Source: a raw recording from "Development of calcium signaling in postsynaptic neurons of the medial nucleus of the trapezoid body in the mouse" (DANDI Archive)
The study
The medial nucleus of the trapezoid body (MNTB) is an auditory brainstem relay of glycinergic neurons, each driven by a giant glutamatergic synapse, the calyx of Held. The authors image calcium in slices from mice aged one day to three weeks, spanning hearing onset (about day 12), while giving receptor agonists or trains of electrical stimuli.

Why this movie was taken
It is one of many recordings made to compare receptor-driven calcium signals across ages; nobody chose it for what it shows. The slice is from a female mouse at postnatal day 21, given DHPG, an agonist of group I metabotropic glutamate receptors; time and dose are not stored. Widefield GCaMP fluorescence brightens as calcium rises. Left: fluorescence, uncorrected for bleaching. Right: dF/F against the first 40 s, roughly bleach-corrected (black -6%, dark grey none, white +18%); the correction, fitted up to the last 40 s, can hide or distort slow changes. Paired light and dark edges suggest movement; slowly darkening cells may be bleaching; bands or uniform shifts may be optical. 100 frames, every second raw frame, about 6 s apart, 0 to 595 s; pixels binned 4x4. No motion correction; scale not recorded; picture may be rotated or mirrored.

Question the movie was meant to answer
Does calcium in MNTB neurons change during the DHPG recording at this age, and if so when and in which cells?

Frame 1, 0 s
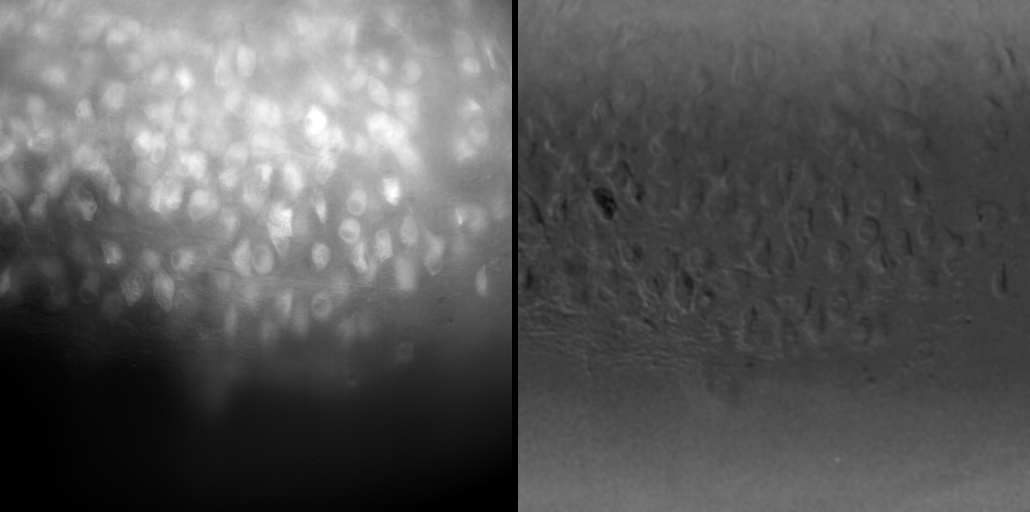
The tissue is the MNTB of a hearing mouse, a cluster of rounded glycinergic neurons that turn precisely timed excitation from the calyx of Held into inhibition for other auditory brainstem nuclei. In life, glutamate from each calyx drives AMPA receptors, and the resulting spikes admit calcium through voltage-gated channels. DHPG bypasses that fast route. It activates mGluR1 and mGluR5, which in many neurons couple through Gq and phospholipase C to IP3, releasing calcium from the ER and sometimes opening cation channels. The experiment asks how much of this pathway remains at P21, well after hearing onset.

Many somata express GCaMP, packed densely on one side and thinning out toward a dim region where few cells are labelled. Several have a bright cytoplasmic rim around a dimmer centre, as expected when GCaMP is kept out of the nucleus. Absolute brightness mixes expression, depth and calcium, so bright cells need not be active.

Most somata sit near their early average, and their paired light and dark edges suggest slight tissue drift. One soma is clearly below its own 40 s average, with a patchy interior; its calcium probably rises later in this baseline window, perhaps spontaneously, though local movement could contribute. A DHPG response cannot be judged yet.

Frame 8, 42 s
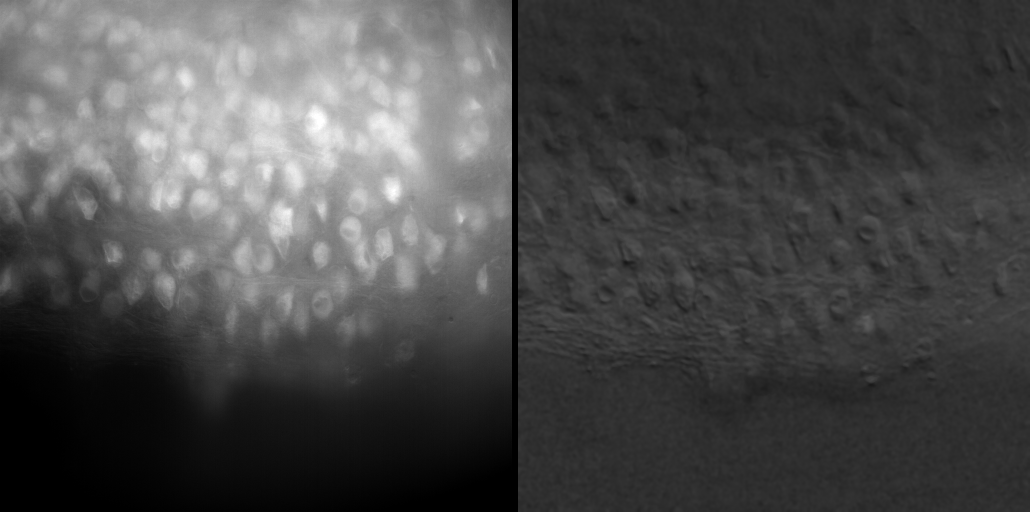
Most MNTB neurons show no convincing calcium rise so far. Their somata carry paired light and dark edges that return more strongly by 36 to 42 s, as expected from slow tissue drift, and the broad bands flicker independently of cell boundaries, so they are optical.

Two cells stand out. The soma that began below its average recovers stepwise and blends into its neighbours by about 24 s. That supports an early calcium rise that then levelled off, although local movement remains possible. A second soma, near the sparsely labelled border, brightens at about 30 s and stays raised through 42 s. Its signal fills a compact patch rather than a pair of edges, so a small, sustained calcium increase is more likely than drift alone.

Such isolated, unsynchronised changes probably reflect spontaneous spiking or release from ER stores. If DHPG had already arrived, it has not recruited the population. With the application time unknown, the later cell cannot be assigned to mGluR activation.

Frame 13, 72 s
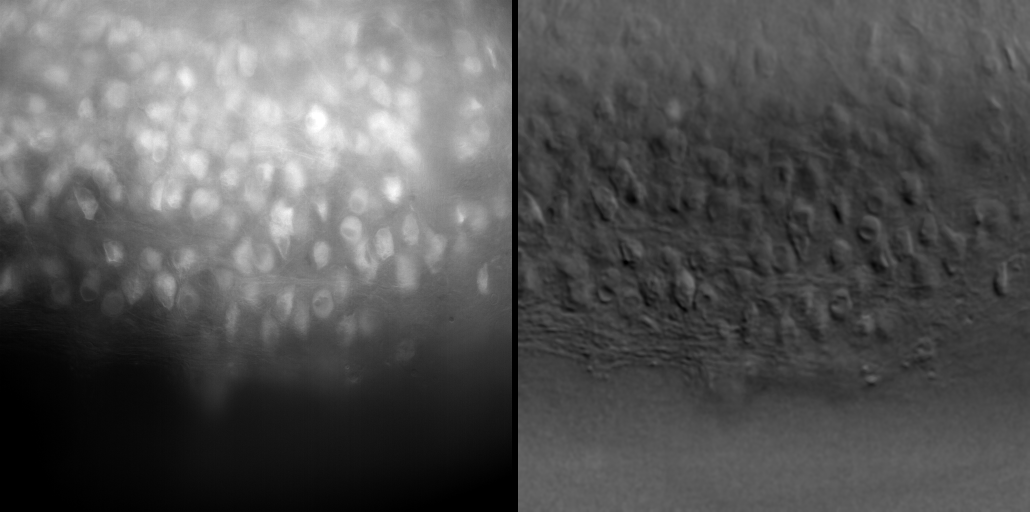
The MNTB population still shows no shared calcium rise by 72 s, so there is no sign of widespread ER release or calcium entry through group I mGluRs. Most somata and the fibre strands between them only gain stronger paired light and dark edges, as the slice keeps drifting. The broad brightening at 72 s reaches the region without labelled cells and ignores cell outlines, so it is optical.

One soma in the densely labelled part becomes a compact bright patch at about 66 s and stays so at 72 s, without a clear dark partner. Its calcium has probably risen slightly, through its own spiking or store release. The earlier cell near the sparse border stays modestly raised, but its patch is now more uneven and mixed with edges, which weakens the case for a purely calcium signal. An elongated soma nearby also brightens from about 48 to 54 s, but its dark flank makes movement a strong alternative. None of these can be tied to DHPG.

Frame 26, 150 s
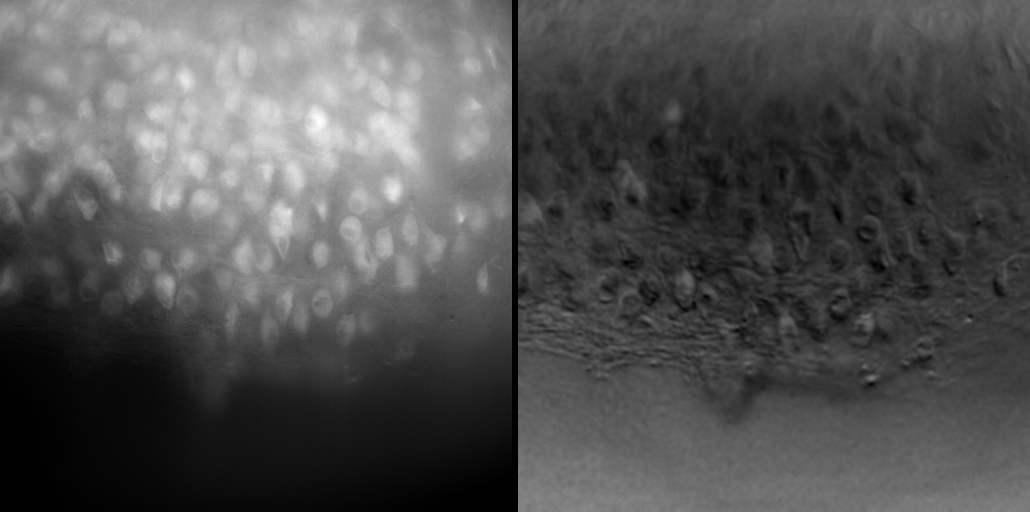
One MNTB neuron passes the peak of a calcium rise and another finishes losing one, while the population still shows no shared response. The soma in the densely labelled part that brightened at about 66 s climbs until about 96 s, then declines slowly through 150 s without a dark partner. The soma that rose in the first 24 s gives up that gain gradually by about 144 s. A climb of 20 to 30 s and a fall lasting a minute or more would fit a spell of firing or store release followed by clearance.

Other candidates are weaker. A neighbouring soma group deeper in the labelled field brightens from about 108 s and is clear by 126 to 150 s. Near the sparse border, the elongated soma stays raised, and a few others become brighter, one only by 138 to 150 s. Slow drift into focus could mimic these, and DHPG timing remains unknown. Most other somata and the surrounding neuropil sink below their baseline together, more likely through residual bleaching or optical change than a collective calcium fall. The brightening at 150 s in the unlabelled region is optical.

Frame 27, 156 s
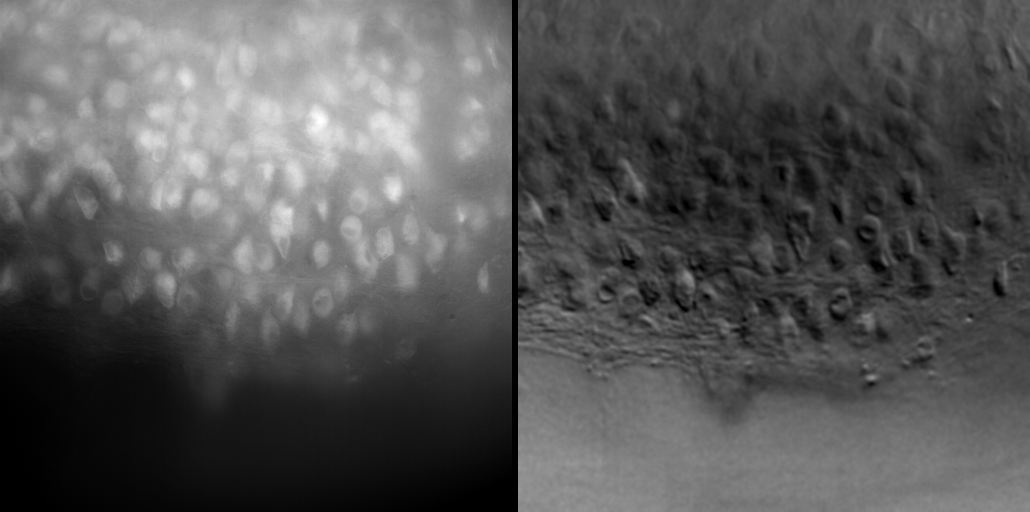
The MNTB neurons show no new shared calcium rise at 156 s; instead the slice appears to shift abruptly. Paired light and dark edges sharpen together on somata throughout the nucleus and on the fibre strands along its border. Receptor-driven release from ER stores should fill cell bodies with signal, not outline cells and fibres alike in a single step.

The shift also tests the candidate responders. The densely labelled soma raised since about 66 s loses only a little more signal in this step, continuing a decline already under way since about 96 s, and it stays brighter than before its rise. Its earlier transient is therefore better explained by calcium rising and being cleared than by focus alone. The deeper soma group stays raised but is now streaked with edges. Near the sparse border, the elongated soma keeps a bright interior, but its dark flank deepens. In these cells a modest calcium elevation cannot be separated from movement, and none can be assigned to DHPG.

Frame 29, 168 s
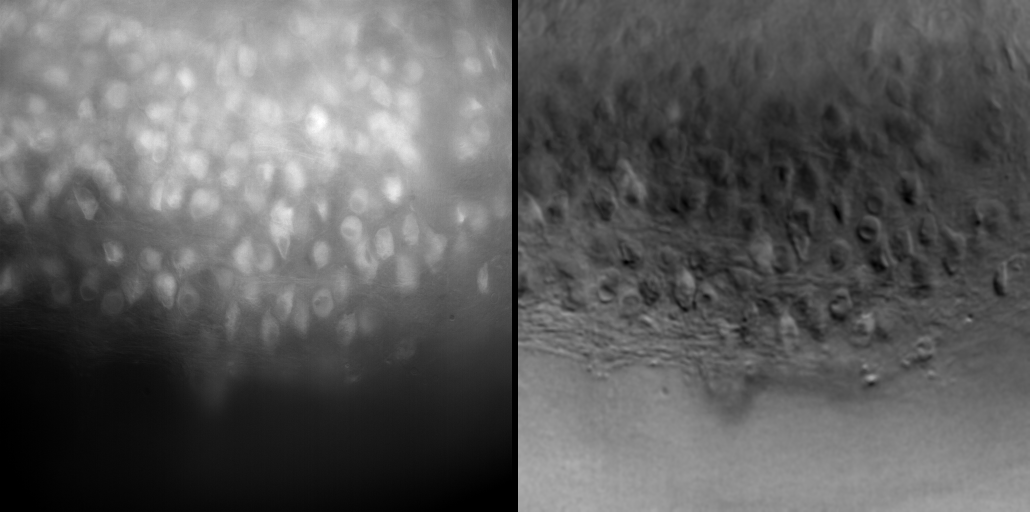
The MNTB neurons still show no shared calcium rise through 168 s, and no new cell clearly joins the candidates. The paired edges on somata and border fibres soften a little at 162 and 168 s but do not disappear, so the slice has probably moved back only partly after its shift.

That partial return is a weak test of the earlier responders. The elongated soma near the sparse border keeps its bright interior and dark flank, the deeper soma group stays raised, and a few other border cells still carry bright patches. Their persistence as the edges soften is compatible with a maintained calcium elevation, but a lasting change in position or focus would do the same. The densely labelled soma keeps more than half of its earlier gain and does not jump back up as the slice returns, so its decline is probably not just displacement. If DHPG is already present, any mGluR-driven calcium signal is small or confined to a few cells.

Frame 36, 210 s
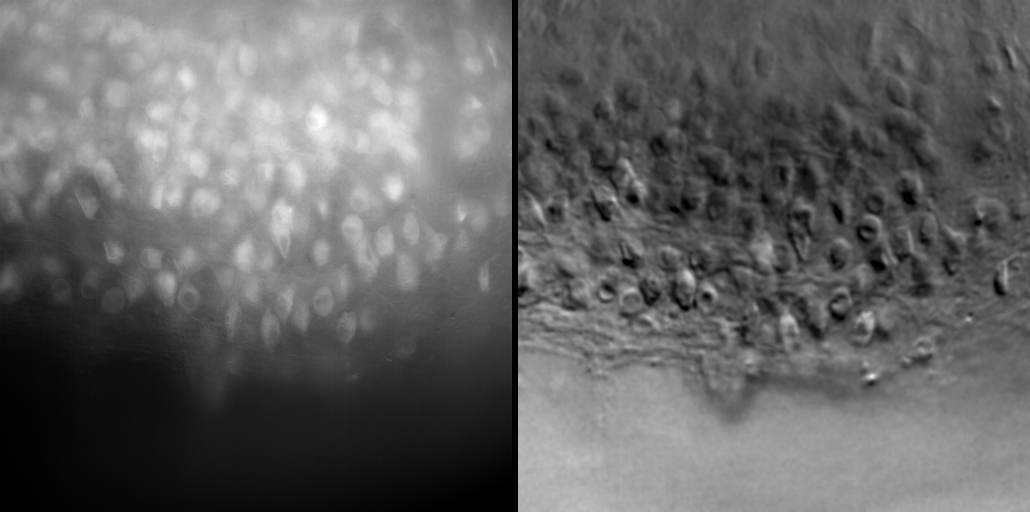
The MNTB neurons still show no shared calcium rise through 210 s; the main change is renewed, gradual movement of the slice. Paired light and dark edges deepen steadily on somata from about 192 s, and the border fibres sharpen with them. Such a match between cell bodies and fibres fits drift or a focus change better than ER release, so the partial return of the slice seen at 168 s did not last.

Near the sparse border, the elongated soma grows brighter inside while its dark flank also deepens, so its gain cannot be read as calcium alone. A round neighbour develops a clearer bright rim around its centre by 198 to 210 s. Calcium rising in cytoplasm that surrounds a GCaMP-poor nucleus could look like this, but so could the rim coming into focus, which is more likely given the simultaneous changes nearby. The deeper soma group stays raised but streaked. Any mGluR-driven signal therefore remains small, sparse or not yet begun.

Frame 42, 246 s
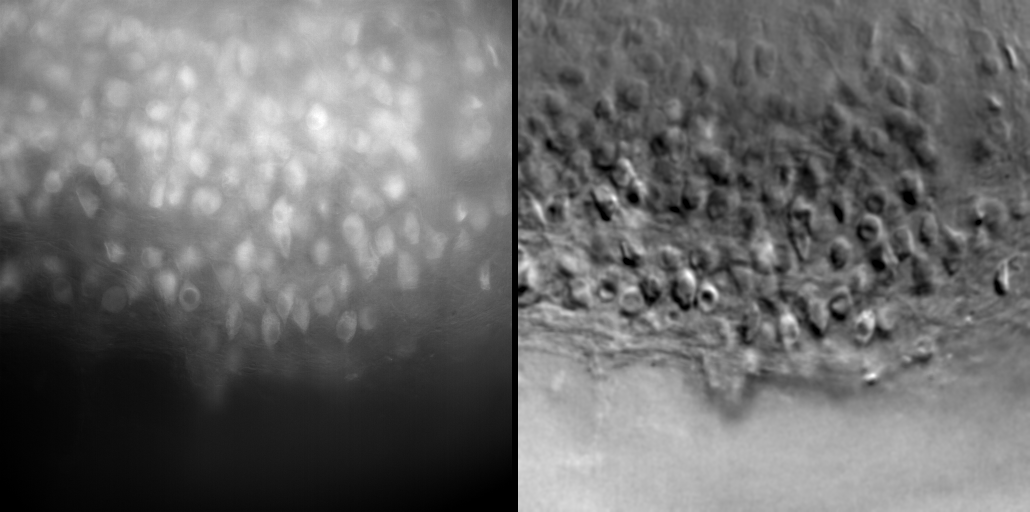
Calcium rises in two individual MNTB neurons of the densely labelled part, while the population still shows no shared response through 246 s. One soma brightens from about 216 s, peaks at 228 s roughly 10% above its earlier fluorescence, and has already lost about two fifths of that gain by 246 s. A second soma a few cells away follows within about 6 s and holds a smaller peak, about 6%, from 234 to 246 s. Both signals fill a compact soma without a dark partner, and a quick climb followed by a slower fall differs from the steady drift around them. A spell of firing or a pulse of store release, then clearance, would give this shape; the near coincidence could be shared input or chance.

The round neuron beside the elongated soma changes more gradually. Its rim sharpens into a nearly closed ring by 246 s, but its centre falls below baseline as it does so and the slice is drifting throughout, so the soma coming into focus is the likelier reading. The elongated soma stays bright with its dark flank, and the deeper group remains streaked. Two responding cells do not show that mGluRs have recruited the nucleus.

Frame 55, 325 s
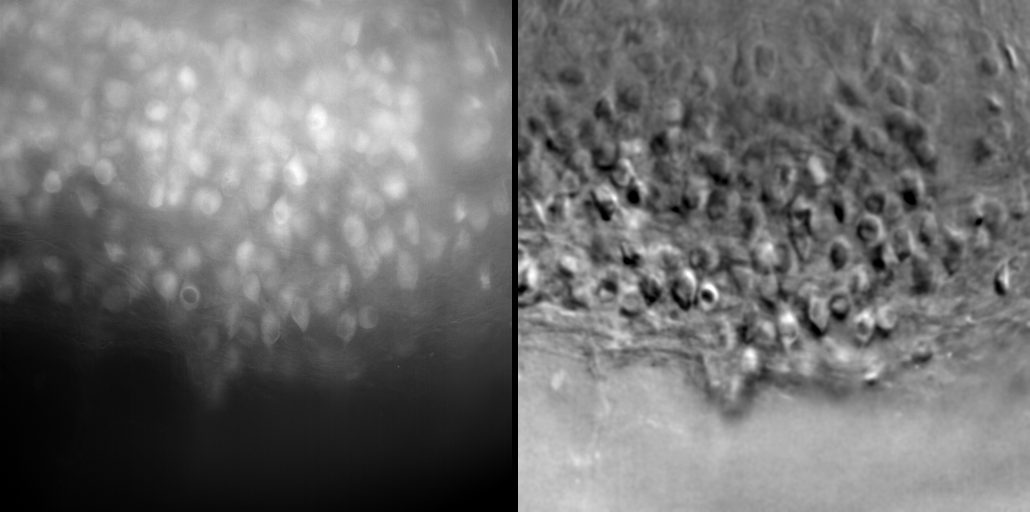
One MNTB neuron in the densely labelled part now shows the clearest calcium rise so far. Its soma is steady until about 295 s, climbs from 301 to 313 s to roughly 12% above its earlier fluorescence, and has lost about a quarter of that gain by 325 s. The slice does shift abruptly at 301 s, but the soma keeps climbing after that step, fills evenly without a dark partner and stands out in the uncorrected fluorescence, so movement is a poor explanation.

A climb of about 12 s that begins to fall at once would fit a burst of firing or ER release through IP3, followed by clearance. Group I mGluRs could drive either, but a spontaneous or unhealthy cell could do the same. Close by, a dim soma flashes by about 6% at 307 s alone and is back at its earlier level by 313 s, a much briefer event that is more like a short spike burst. Farther into the dense labelling, another soma starts to brighten at about 319 to 325 s.

The soma that rose at 216 s loses half its peak by about 258 s and most of the rest by 295 s, completing a transient rather than a focus change. The round neuron's ring holds steady. The population remains unrecruited.

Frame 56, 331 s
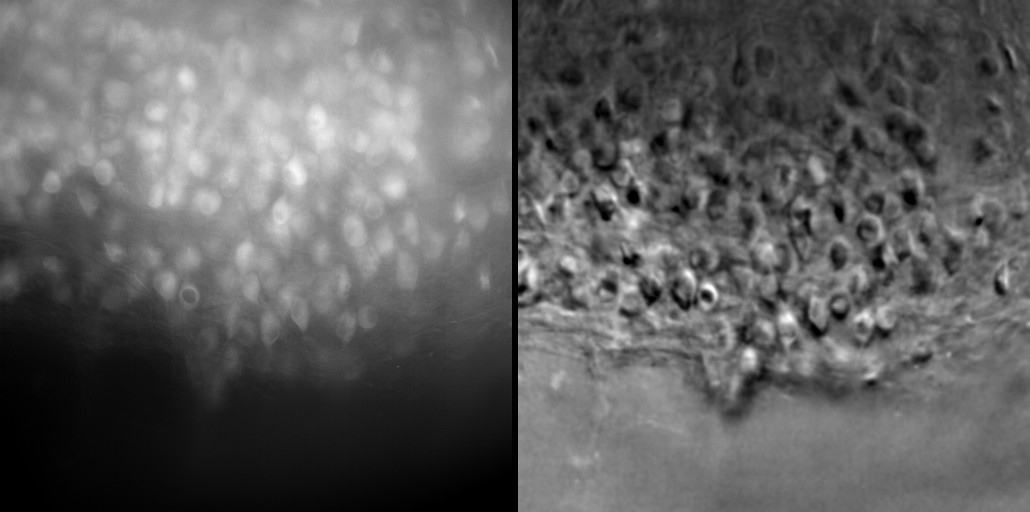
Calcium rises in one MNTB neuron deep in the densely labelled part between 325 and 331 s, while the population shows no shared change. That soma has been brightening since about 319 s and takes its largest step here, standing out further from its surroundings although the field as a whole darkens slightly. The darkening covers the region without labelled cells too and leaves contrast within most somata unchanged, so a shift in illumination or background light explains it better than calcium being cleared from all the neurons at once.

The soma that rose from 301 to 313 s still stands out from its neighbours but continues to dim slowly from its peak, more like clearance after a pulse of entry or release than a sustained elevation. The two cells rose about 20 s apart, so they were probably not driven by one synchronous input. The round neuron's ring and the elongated soma's bright interior and dark flank hold. Any DHPG effect remains unproven and, so far, expressed cell by cell.

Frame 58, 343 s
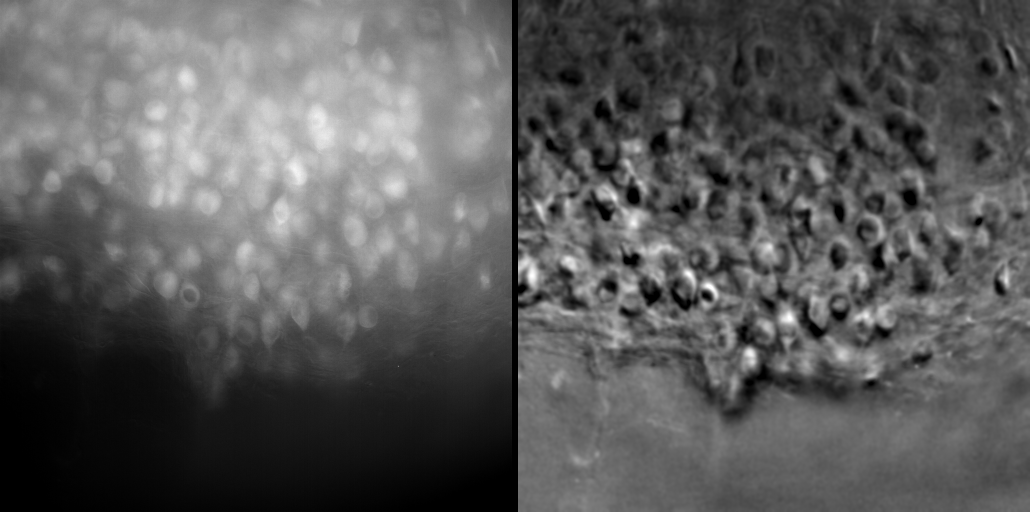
The slice moves again rather than the MNTB neurons raising their calcium together. Between 337 and 343 s, the round neuron's ring becomes lopsided: it stays bright on one side while its dark centre extends through the opposite rim. The dark flanks of the elongated soma and several neighbours deepen in the same step, and the border fibres sharpen too. Calcium leaving one side of a small soma would even out by diffusion within seconds, so displacement or refocusing is far more likely, and this ring is evidently sensitive to position.

Two neurons in the densely labelled part are at different stages of a calcium transient. The soma that started to rise at about 319 s peaks at 337 s and begins to fall by 343 s. The one that peaked at 313 s has now lost about two fifths of its gain, still filling its cell body without a new dark partner. Such a decline over tens of seconds favours pumps and exchangers clearing calcium after firing or release has stopped, rather than continuing entry. Neither has a demonstrated link to DHPG.

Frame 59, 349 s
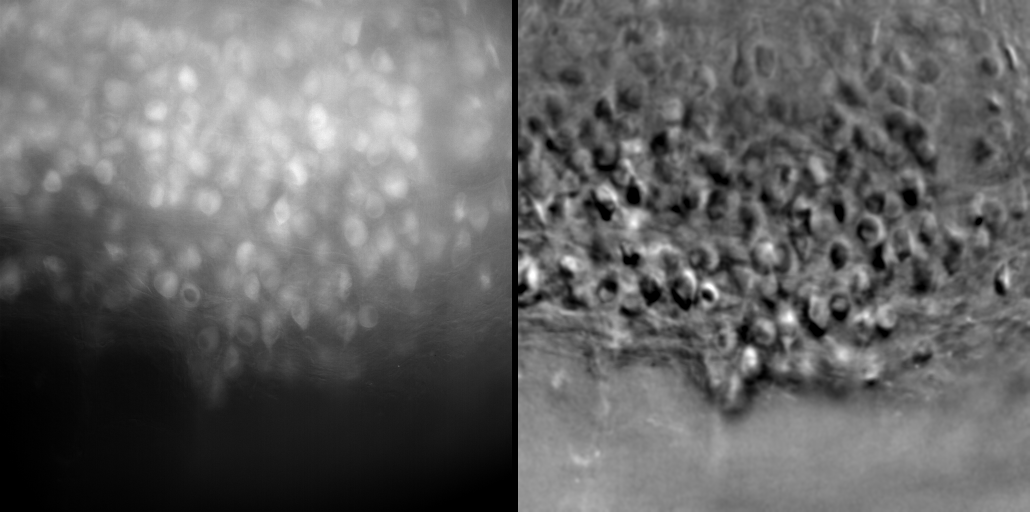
The MNTB neurons show no shared calcium change between 343 and 349 s, only continued recovery in the two cells that fired most recently. The modest brightening is spread across the densely labelled tissue and the region without labelled cells, and the contrast within most somata hardly changes. Calcium release or entry through group I mGluRs should raise the neurons above their unlabelled surroundings, so a shift in illumination or background light is the better explanation. It roughly reverses the field-wide darkening seen at 331 s.

Against that brightening, the soma that peaked at 313 s dims further and has now lost about half of its rise, and the one that peaked at 337 s is also falling. Losing half the signal in about 35 s fits calcium clearance in both. The slice is still creeping slightly; the round neuron keeps its lopsided ring and the elongated soma its bright interior and dark flank. The active cells remain scattered among unresponsive neighbours, so there is still no population response attributable to DHPG.

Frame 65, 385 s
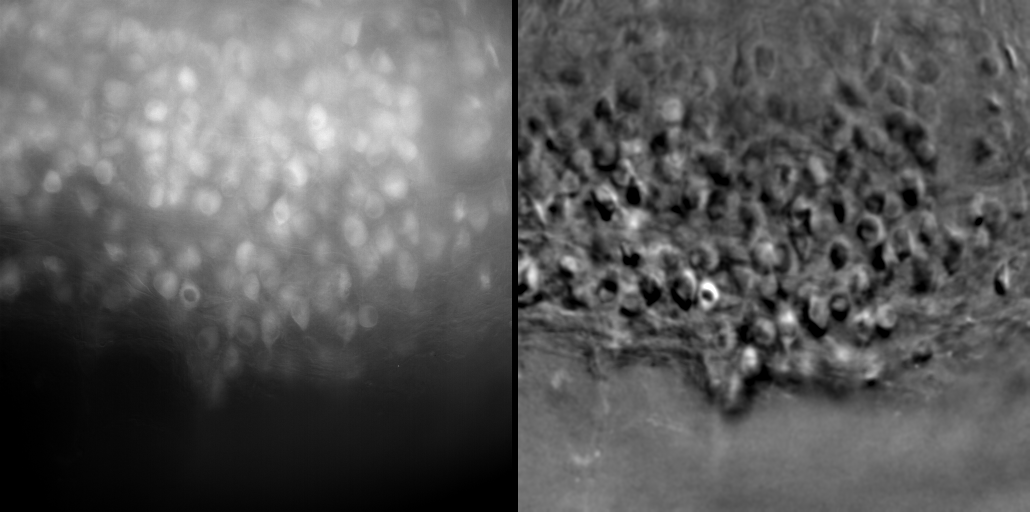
Calcium very probably rises in the cytoplasm of the round neuron near the sparse border. Its lopsided rim thickens from 355 s and closes into a broad bright ring by 361 to 367 s, doubling its contrast with its surroundings and gaining about 10% in the uncorrected fluorescence, then loses roughly a third of the gain by 385 s. The slice moves a little at 355 s, but the ring keeps climbing to 367 s while the tissue is nearly still and the flanks of the adjacent elongated soma hardly change, so the doubt raised by its sensitivity to position is reduced.

A rise over about 12 s with slower recovery would fit store release followed by clearance, or a spell of firing; the movie cannot separate them. The soma that peaked at 313 s keeps fading towards a plateau at about two fifths of its gain. Two other somata in the dense labelling change: the one that first brightened at 66 s gains modestly again from about 361 s, and a soma nearby starts a new climb at about 379 s. Most neighbours do not join in, so any mGluR response remains sparse and unproven. The background darkening at 385 s is optical.

